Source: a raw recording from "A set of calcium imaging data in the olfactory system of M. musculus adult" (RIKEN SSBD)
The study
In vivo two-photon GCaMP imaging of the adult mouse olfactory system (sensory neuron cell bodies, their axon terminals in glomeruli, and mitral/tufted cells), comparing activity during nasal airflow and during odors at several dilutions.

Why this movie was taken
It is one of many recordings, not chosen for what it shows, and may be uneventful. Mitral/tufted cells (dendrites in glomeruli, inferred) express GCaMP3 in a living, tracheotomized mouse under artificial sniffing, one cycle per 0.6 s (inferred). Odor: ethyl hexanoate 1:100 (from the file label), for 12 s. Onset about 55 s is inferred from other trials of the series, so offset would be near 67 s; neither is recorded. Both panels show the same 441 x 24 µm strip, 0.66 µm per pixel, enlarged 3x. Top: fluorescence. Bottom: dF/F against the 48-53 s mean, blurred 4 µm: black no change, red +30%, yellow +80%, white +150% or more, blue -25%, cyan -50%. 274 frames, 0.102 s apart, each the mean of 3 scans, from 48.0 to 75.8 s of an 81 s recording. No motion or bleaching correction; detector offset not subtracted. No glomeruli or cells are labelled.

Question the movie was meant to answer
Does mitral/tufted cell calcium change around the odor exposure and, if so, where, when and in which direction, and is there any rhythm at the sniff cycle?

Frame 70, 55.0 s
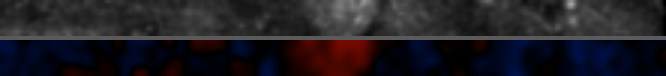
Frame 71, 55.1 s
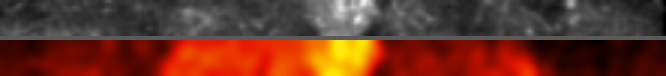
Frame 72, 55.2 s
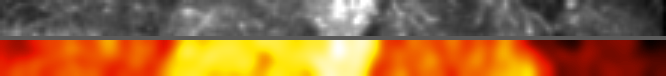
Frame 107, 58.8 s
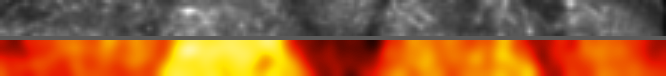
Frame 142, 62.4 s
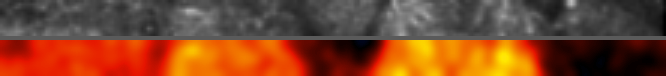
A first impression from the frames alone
The earliest and strongest tuft shuts down within about 3 s and loses even its airflow rhythm for over ten seconds. Seen: the tuft reaches +150% or more, falls with a time constant near 0.5 s to about +20% by 58 s, and then swings less per sniff than before odor until about 72 s, while adjacent domains keep swinging by about 25% per sniff. Known: strong odor can reduce output of sensitive glomeruli, and inhibition, receptor adaptation and depolarization block are all candidates. Inference: loss of the weak airflow rhythm is more informative than loss of the odor response, because simple competition for odor binding need not remove it. It points to block of the sensory axons, strong presynaptic inhibition or silencing of the output cells.

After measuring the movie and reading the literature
Strong odor nearly silences an early-responding glomerulus
In four of four repeats at one spot in what is presumably one mouse, a strong fruity odor drove one cluster of olfactory output dendrites hard for about two seconds, after which its brightness fell back and it nearly stopped following the sniffs until about five seconds after the odor probably ended; the cause was not tested.

The tests that would settle the cause could not be run: no axon-terminal, weaker-odor or pharmacology movie was available, and no sniff or odor trace exists. What follows is one tuft in four repeat trials of one field, presumably in one mouse.

Before odor the tuft follows each artificial sniff by about 6.5-7% of its resting fluorescence. At the inferred onset of ethyl hexanoate it rises first, by less than one frame but in the same order in 4 of 4 trials, to at least +310 to +338%. Half of this is gone by 57 s, with a time constant of 0.5-0.8 s, near what a slow indicator allows (established knowledge). A pedestal of +20 to +25% lasts to 62 s, and the mean then slips to -6 to -11% near 69-70 s. In 4 of 4 trials the sniff rhythm falls below half from about 58 s and stays there until 72-74 s, while neighbouring domains swing 23-34%. The rhythm is strongly reduced, not abolished: a residue above noise remains in 3 of 4 trials during odor and 2 of 4 just after, some of it probably spill-over.

Clipping makes the peak a lower bound but not the decay. Averaging three scans, or averaging across the tuft, did not create the loss: block-wise amplitudes fall alike, and removing up to 15% of neighbour signal uncovers no hidden rhythm.

Several results limit the first reading. A second tuft does the same later and less completely. D2 has a larger fractional response yet keeps its rhythm, so strong drive alone does not predict collapse. The returning rhythm is shifted by 138-160 degrees, but non-collapsing D2 and D3 shift too, so it may be a response to lingering odor and says nothing special about the collapse.

My preferred inference is loss of sensory drive through adaptation or spike failure in the sensory neurons. High-concentration adaptation is reported as peripheral (Lecoq 2009, as cited), and suppressed output calcium usually goes with reduced glutamate. Presynaptic or lateral inhibition fits nearly as well. Block of the output cells is unlikely because calcium falls below its starting level. Rhythm loss therefore does not single out a mechanism.

The nearest paper opened, PMC8059884, already shows more adaptation and weaker sniff coupling at higher concentration, notably for esters. Left as new is the near-loss of a pre-existing airflow rhythm that outlasts the odor. The likely source paper could not be read and may plot these very traces. This is a clean new case of a known kind.

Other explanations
1. Strong inhibition (GABA-B or dopaminergic presynaptic, interglomerular, granule-cell), about 32%. For: explains near-silence and the dip. Against: neighbours keep swinging 23-34%; little M/T suppression without reduced glutamate in print, though presynaptic inhibition also lowers glutamate. Not testable here.

2. Depolarization block of mitral/tufted cells, about 5%. Should keep dendritic calcium high (established knowledge); F instead falls to -6 to -11%. The slow +20 to +25% pedestal until 62 s is a weak point in its favour.

3. Antagonism or competition at the receptor, about 3%: does not fit a +300% initial excitation.

4. Artefact, about 5%. Clipping: unclipped pixels decay alike. Averaging over a tuft with mixed phases: block-wise rhythm, computed without phase averaging, falls from 6.7-7.3% to 1.2-2.0% and 0.5-2.0%. Spill-over cancelling a hidden rhythm: subtracting up to 15% of D2+D3 never raises it above 1.8%. Vasodilation may add to the dip but cannot remove a rhythm.

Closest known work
Nearest opened: PMC8059884. Glutamate input to M/T tufts in mice; 10-fold higher concentration gives more adaptation and lower inhalation coherence (0.86 to 0.56), notably for esters; suppressive M/T calcium nearly always goes with reduced glutamate. Same: adaptation and weaker sniff locking at high concentration. Differs: 2-8 s odor; the passages read do not describe near-loss of the pre-odor airflow rhythm or its persistence after odor. That detail is what is left as new.

PMC6666444, Lecoq 2009, "Peripheral adaptation codes for high odor concentration in glomeruli": not openable; known only through citations. Rat; locates high-concentration adaptation in sensory neurons.

PMC4585128 (opened): 30 s odor habituates glomeruli, nerve stimulation still works; peripheral. Wide-field, no rhythm.

PMC5719977 (opened): mitral cells adapt to about 50% by 15 s; somata, far less complete.

PMC4672005 (opened): M/T responses adapt after the first sniff.

PMC7378796 and PMC13116878 (opened): odor-free airflow-locked activity; cite Iwata 2017.

PMC5517565 and PMC12236928 (opened): concentration coding; no such collapse in the passages read.

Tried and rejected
- Clipping as cause of decay: rejected.
- Frame repeats, drift, bleaching: rejected.
- Insensitive rhythm measure: rejected; it finds the pre-odor rhythm here and 23-34% swings nearby.
- Phase cancellation by averaging within the tuft: rejected by block-wise amplitudes.
- Cancellation by neighbour spill-over: rejected for 0-15% spill-over. Part of the odor-time residue is itself spill-over-like: subtracting 3-10% lowers it to 0.3-1.0%.
- "Complete loss of rhythm": dropped, residue above noise in 3 of 4 and 2 of 4 trials.
- "Most responsive collapses": dropped, D2 has the larger dF/F.
- Phase reversal as specific to collapse: dropped. Lead, right, D2 and D3 all shift by 128-180 degrees in 4 of 4 trials; only the left domain keeps its phase, within 21 degrees. A changed sniff phase is disfavoured by the left domain but cannot be excluded without a sniff trace.
- Blue fraction in the dF/F panel: baseline is 30-39% blue, not relied on.
- Lower dilution: not available.

